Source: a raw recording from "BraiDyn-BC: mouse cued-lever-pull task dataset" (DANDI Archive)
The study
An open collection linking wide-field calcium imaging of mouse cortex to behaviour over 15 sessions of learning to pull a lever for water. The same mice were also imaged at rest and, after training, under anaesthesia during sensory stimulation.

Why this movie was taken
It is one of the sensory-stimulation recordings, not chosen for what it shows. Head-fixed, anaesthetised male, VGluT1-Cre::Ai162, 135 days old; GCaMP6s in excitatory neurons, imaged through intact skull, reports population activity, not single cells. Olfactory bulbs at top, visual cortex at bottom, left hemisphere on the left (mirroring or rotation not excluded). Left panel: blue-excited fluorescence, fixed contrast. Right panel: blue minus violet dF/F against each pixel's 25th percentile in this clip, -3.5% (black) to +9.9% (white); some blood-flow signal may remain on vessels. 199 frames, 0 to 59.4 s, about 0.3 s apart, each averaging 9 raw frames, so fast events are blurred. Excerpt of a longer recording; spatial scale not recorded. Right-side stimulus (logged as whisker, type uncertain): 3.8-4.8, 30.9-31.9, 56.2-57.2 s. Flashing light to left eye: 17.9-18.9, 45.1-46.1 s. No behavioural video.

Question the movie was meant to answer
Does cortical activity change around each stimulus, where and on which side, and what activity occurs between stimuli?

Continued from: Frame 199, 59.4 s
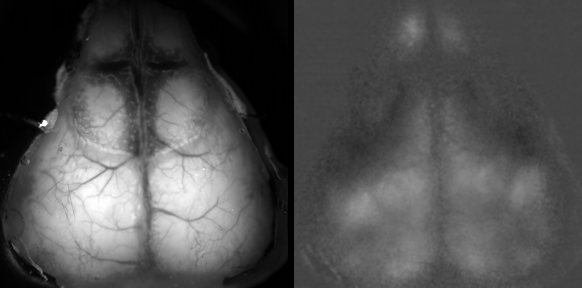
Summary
Excitatory neurons in this anaesthetised cortex excite one another locally, across the callosum and through thalamic loops, so they generate activity without input. GCaMP6s shows them alternating between widespread active states (0.3, 4.2, 28.8 s) and deep silence (5.4, 42.6 s), probably up and down states. Over several seconds, paired anterolateral frontal areas tend to oppose medial and posterior cortex: frontal activity dominates at 7.5 and 51.3 s, whereas medial, parietal and lateral somatosensory activity dominates at 28.8 and 59.4 s. Shutdown has no fixed origin: it starts frontally at 23.7-24.0 s, posteriorly at 42.3 and 51.3 s, and almost everywhere together at 4.5 s. The hemispheres move closely together, least so in somatosensory cortex, where patches often lead or lag on one side. Lateral visual cortex rises strongly after both left-eye flashes, peaking near 19.5 and 47.4 s, and the left side takes over after every right-side stimulus. Bone edges mirror only the cortex beside them, so they probably carry scattered light rather than revealing a global optical fault, and the large swings are present in the blue-excited fluorescence itself. Some blood-flow signal may still remain.

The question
The movie answers this largely. Both left-eye flashes are followed by bilateral visual activity above 8%, larger or longer-lasting on the right (19.5-20.7 and 46.8-47.7 s), consistent with a crossed visual response, assuming the image is not mirrored; the left side leads briefly at 18.9-19.2 s. After each right-side stimulus, left lateral visual cortex gains on the right (4.5, 31.5-33.0, 56.7-57.9 s); this gain is 2.9 to 3.9 points, larger than in any stimulus-free stretch of the clip, where it never exceeds 1.9. The stimulus logged as whisker therefore probably had a visual component. Another mouse of this dataset given the same uncertain stimulus also responds in visual cortex, strongly on the left, whereas recorded right whisker-pad stimulation in a third mouse favours left lateral somatosensory cortex. No such crossed whisker response is shown here. Right-side stimuli also coincide with or precede widespread surges at 4.2, 31.2 and 56.7 s, but the last two were already building. Spontaneous activity is large and continuous and includes visual activity without a stimulus (6.0, 23.7 s), though weaker than after stimuli. With two or three trials, response size cannot be estimated well.

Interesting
1. Anterolateral frontal and posterior cortex trade dominance over several seconds (7.5, 24.9, 39.6, 51.9 s), but their faster fluctuations are not opposed. In ketamine-anaesthetised mice, delta-band calcium activity also shows anticorrelated front-back structure (PMC5648115). They may be separately paced networks competing through inhibition or thalamic drive. I am fairly confident of individual opposing episodes, less of a steady rhythm, and unsure of the mechanism. Correlating regions over the full recording, then silencing one optogenetically, would test it.

2. Somatosensory patches can stay deeply silent on one side while neighbours recover: right at 7.5 s, left at 43.5 s. Refractoriness fits the right patch, which had stayed active longest, but not the left, whose counterpart had. Local inhibition or focal blood-volume change is possible; my confidence is low. Electrode recordings with separate haemodynamic imaging would distinguish these.

3. Olfactory bulb signal drifts slowly, stronger on the left in the second half, and is only weakly and positively related to cortical activity; both bulbs step up at 56.7 s, just after the third right-side stimulus. Breathing, odour or the stimulus itself could drive VGluT1-lineage mitral and tufted cells. I am moderately sure of the signal and unsure of its cause. Recording respiration and blocking one nostril would test it.

